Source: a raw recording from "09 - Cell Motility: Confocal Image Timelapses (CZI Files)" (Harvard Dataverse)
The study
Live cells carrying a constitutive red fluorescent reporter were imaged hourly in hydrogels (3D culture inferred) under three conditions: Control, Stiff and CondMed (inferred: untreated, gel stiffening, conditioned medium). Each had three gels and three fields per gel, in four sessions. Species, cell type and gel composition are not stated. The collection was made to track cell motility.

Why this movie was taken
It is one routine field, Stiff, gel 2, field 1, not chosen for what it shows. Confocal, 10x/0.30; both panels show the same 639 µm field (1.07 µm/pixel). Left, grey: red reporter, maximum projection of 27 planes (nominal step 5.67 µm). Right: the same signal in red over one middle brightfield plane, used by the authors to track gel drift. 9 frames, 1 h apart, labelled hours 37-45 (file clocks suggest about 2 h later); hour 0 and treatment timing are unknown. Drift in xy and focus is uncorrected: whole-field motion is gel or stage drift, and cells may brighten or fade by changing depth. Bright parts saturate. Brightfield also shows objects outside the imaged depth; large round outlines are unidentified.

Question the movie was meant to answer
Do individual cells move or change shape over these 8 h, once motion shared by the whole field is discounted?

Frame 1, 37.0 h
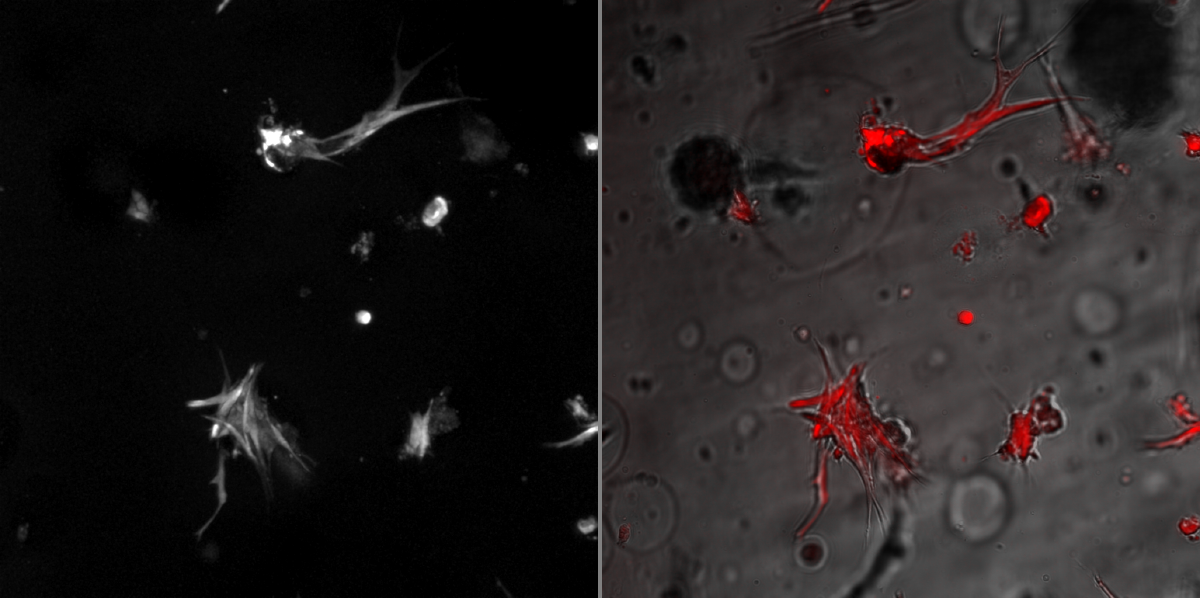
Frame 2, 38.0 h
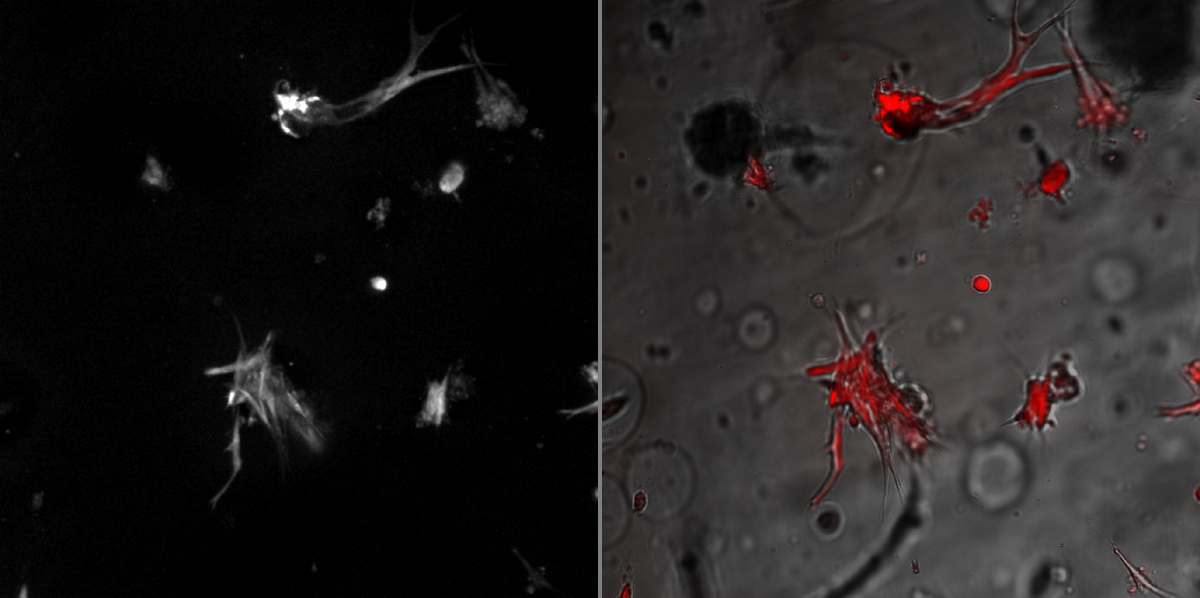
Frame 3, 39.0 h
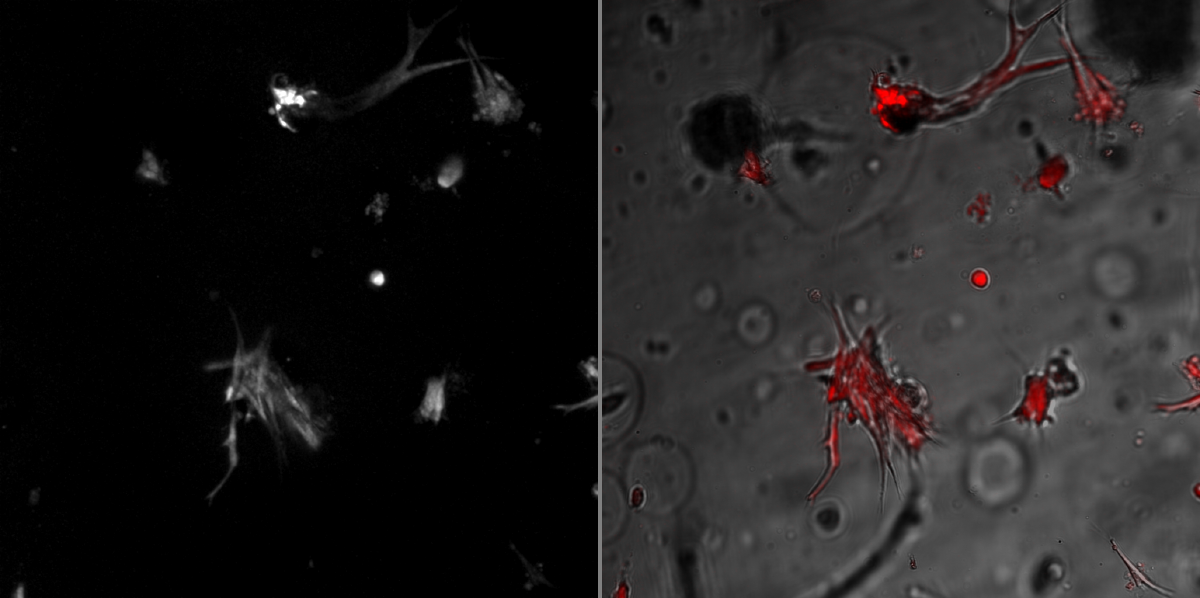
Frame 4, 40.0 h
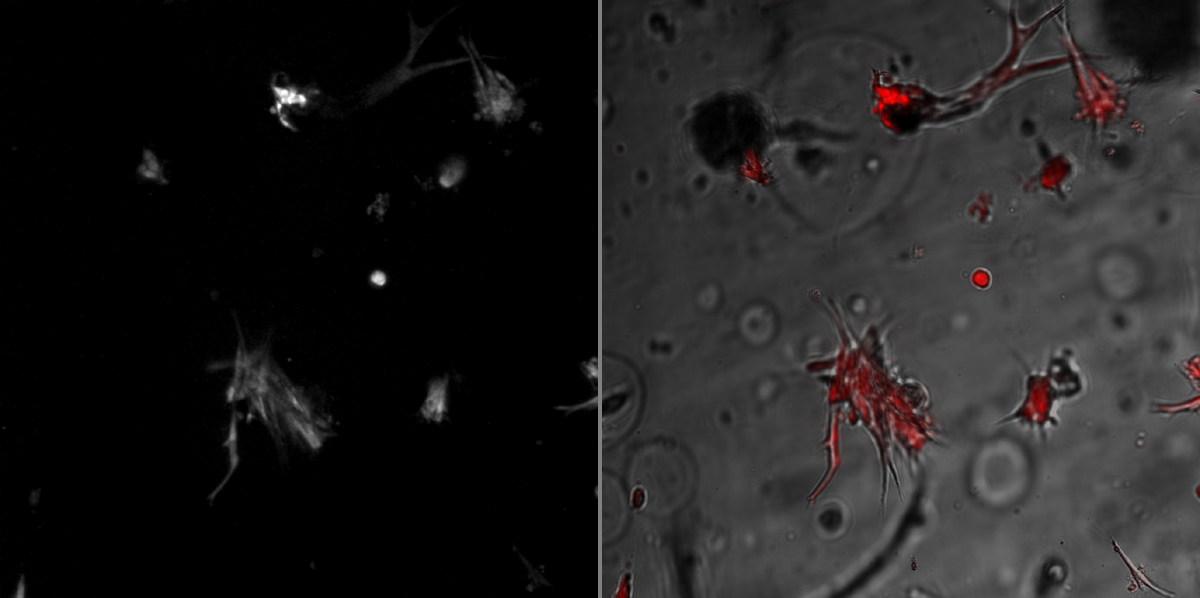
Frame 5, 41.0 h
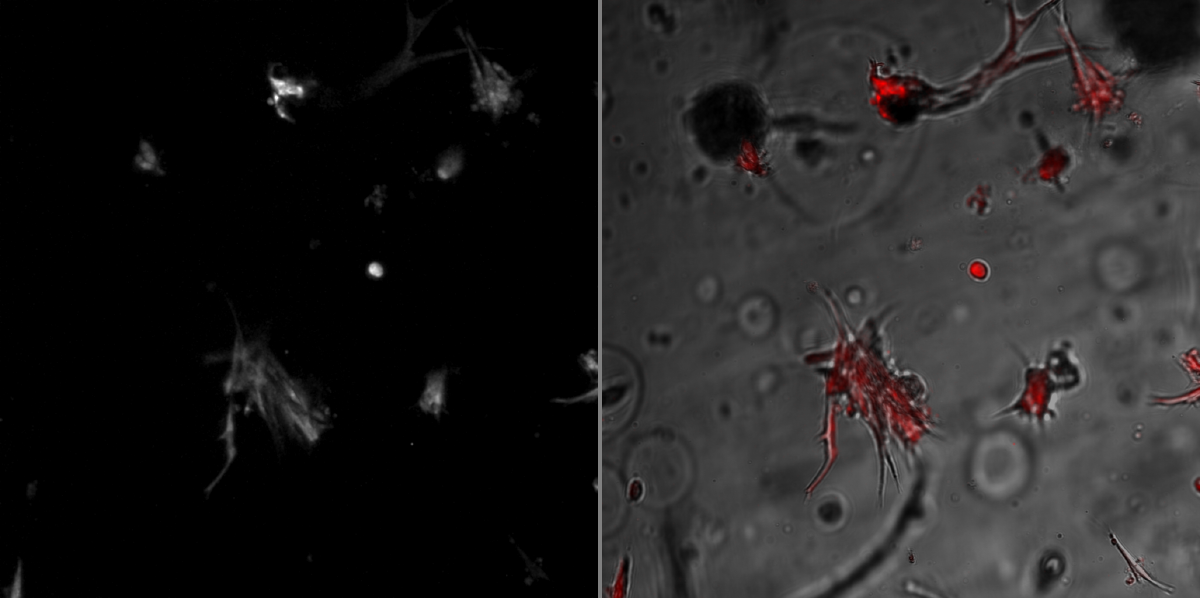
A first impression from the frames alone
Stiffened gel expands steadily while control gels hardly change. Seen: by the notes' measurements, cells separate in proportion to distance by about 2.5-3% over 8 h, fastest at first; the four stiff fields measured give about 2.4-3.8% and two control fields stay within about 0.3%. Established: at fixed chemistry, added crosslinks usually reduce hydrogel swelling. Lateral expansion after stiffening is therefore not the simplest expectation. Inference: relaxation after a medium or reagent change, added charge or polymer, warming, or gel degradation by cells could cause it. Slow separation like this could be misread as dispersive motility in raw tracks. Treatment timing is unknown, and two control fields are few.

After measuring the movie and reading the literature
Gels labelled stiffened widen; control gels hardly change
In one field from each of three gels labelled "Stiff", cells and other embedded objects spread apart by about 2-3% over eight hours, ever more slowly, while fields from two untreated gels stayed the same to about 0.3%; why is not known.

No beads, cell-free gels, z data or treatment times exist here, so the cause of what follows is untested, and controls are not matched for depth drift. Within those limits, 3 of 3 Stiff fields (one per gel) widen over 8 h, and 0 of 2 Control and 0 of 1 conditioned-medium fields do.

Using every complete track with no outliers removed, dilation was 2.1% in the main field (95% CI 0.9-3.1), 2.7% (2.1-3.5) and 3.2% (2.7-3.7) in the other Stiff gels; controls gave 0.05% and -0.31%. Objects moved outward in 24/38, 22/22 and 33/36 cases. The first reader's contrast holds, but 'steadily' does not: the main field's fluorescence rate fell from 0.54 to 0.18% per hour.

Could the imaging have produced it? A magnification change would also stretch controls, which were imaged in turn. Focus is harder. Brightfield is a single plane, sharpness changed 2-7 times more in Stiff than in controls, and brightfield dilation correlates with it across fields (rho 0.72). The fluorescence maximum projection is the better witness: it shows 2.5% in the main field (12/12 cells outward) and 2.9% in gel 3 (6/6), but gel 1 had no usable tracks, so that gel rests on brightfield alone. A projection also hides vertical strain and mixes depths: in the main field, red and non-red objects slid about 10 px past each other, and brightfield showed no clear x stretch. All-track affine fits explain only 38-68% of relative motion.

The conditioned-medium field also changed focus and gave an uneven apparent contraction of 2.1% (R2 0.39). This warns that a field drifting in depth can show a scale change of this size; whether that one is real is unknown.

My reading is real lateral swelling of the Stiff gels, at about 0.8. Non-red objects take part, so cell motility is not needed. The trigger is inference: a decelerating expansion suits re-equilibration after handling, medium, reagent or temperature change. Stiffening chemistry itself is less expected, because the nearest paper I opened found the opposite sign: stiffened PEG gels lowered their swelling from about 36 to 12 (PMC6473751).

The record reports none of this and no source paper was found. What is left is practical: after subtracting mean drift alone, Stiff landmarks still seem to move 5-8 µm in 8 h against 1.2 µm in controls, so shift-only correction could overstate motility in these Stiff fields. Affine or local 3D correction, the unopened fields, and sham-treated or cell-free gels would test it.

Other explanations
1. Brightfield perspective with focus drift. For: rho 0.72 across fields, 0.86 within Stiff G1 I1; controls drift least in depth. Against: fluorescence agrees in 2 of 2 measurable Stiff fields. About 0.08 as the whole explanation; cannot be excluded for G1 I1 alone. The direction of focus drift was not measured.

2. Depth-dependent sliding (shear) misread as dilation. For: 9.5 px class offset in G2 I1; low affine R2. Against: dilation stays above zero with the offset in 3 of 3 Stiff fields (only 3 and 5 red objects in G1 and G3). About 0.07 as the main cause; a contributor in G2 I1 and CondMed.

3. Magnification or stage-scale change. Against: fields of a session were imaged in turn and 2 of 2 controls stay within about 0.3%. Under 0.03.

4. Dispersive cell motility. Against: non-red objects, whose identity is unknown, separate too (class 0 fits, 3 of 3 Stiff fields). About 0.02.

5. Triggers if the strain is real (all untested, inference): handling, medium or reagent exchange shared by the Stiff wells 0.5; the stiffening chemistry itself 0.2; degradation by cells 0.1; other 0.2.

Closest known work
PMC6473751, nearest opened (swelling passages read): tyrosinase-stiffened PEG-norbornene peptide gels. Same: stiffening of a formed gel, with swelling measured. Differs: volumetric swelling fell (about 36 to 12) as modulus rose from about 1 to 4 kPa, the opposite sign; endpoint measurement, no strain followed in live culture. Left as new: only the hour-by-hour in-plane strain in this dataset and its size as a bias in motility tracking.

PMC4764908 (passages read): light-stiffened gels with hepatic stellate cells. Same: in situ stiffening under cells. Differs: the passages returned give no swelling measurement or expansion tracked from cells.

PMC11313792 (not opened; abstract): PEG gels given a second network by soaking in monomer and curing, swelling studied. A lead only.

PMC11355451 (not opened; abstract): fiducial-free drift alignment in time-lapse; the abstract addresses stage drift.

PMC6804226 (not opened; abstract): review of hydrogel swelling mechanics.

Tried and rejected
- Claim that CondMed drifts in focus in the opposite direction to Stiff: never measured, withdrawn.
- Claim of R2 0.99 for Stiff G3 I2: true only for 21 of 36 tracks after outlier rejection; with all tracks R2 is 0.68.
- Calling non-red objects inert debris: identity unknown, withdrawn.
- Fluorescence tracking in Stiff G1 I1 and CondMed: 0 and 2 complete tracks.
- Exponential fits: time constants 4.5-8.7 h poorly constrained; only deceleration claimed.
- CondMed as a contracting gel: poor fit, objects slide past each other. Left open.
- Bright-spot centroid pairs in CondMed: the same cells are not visible throughout.

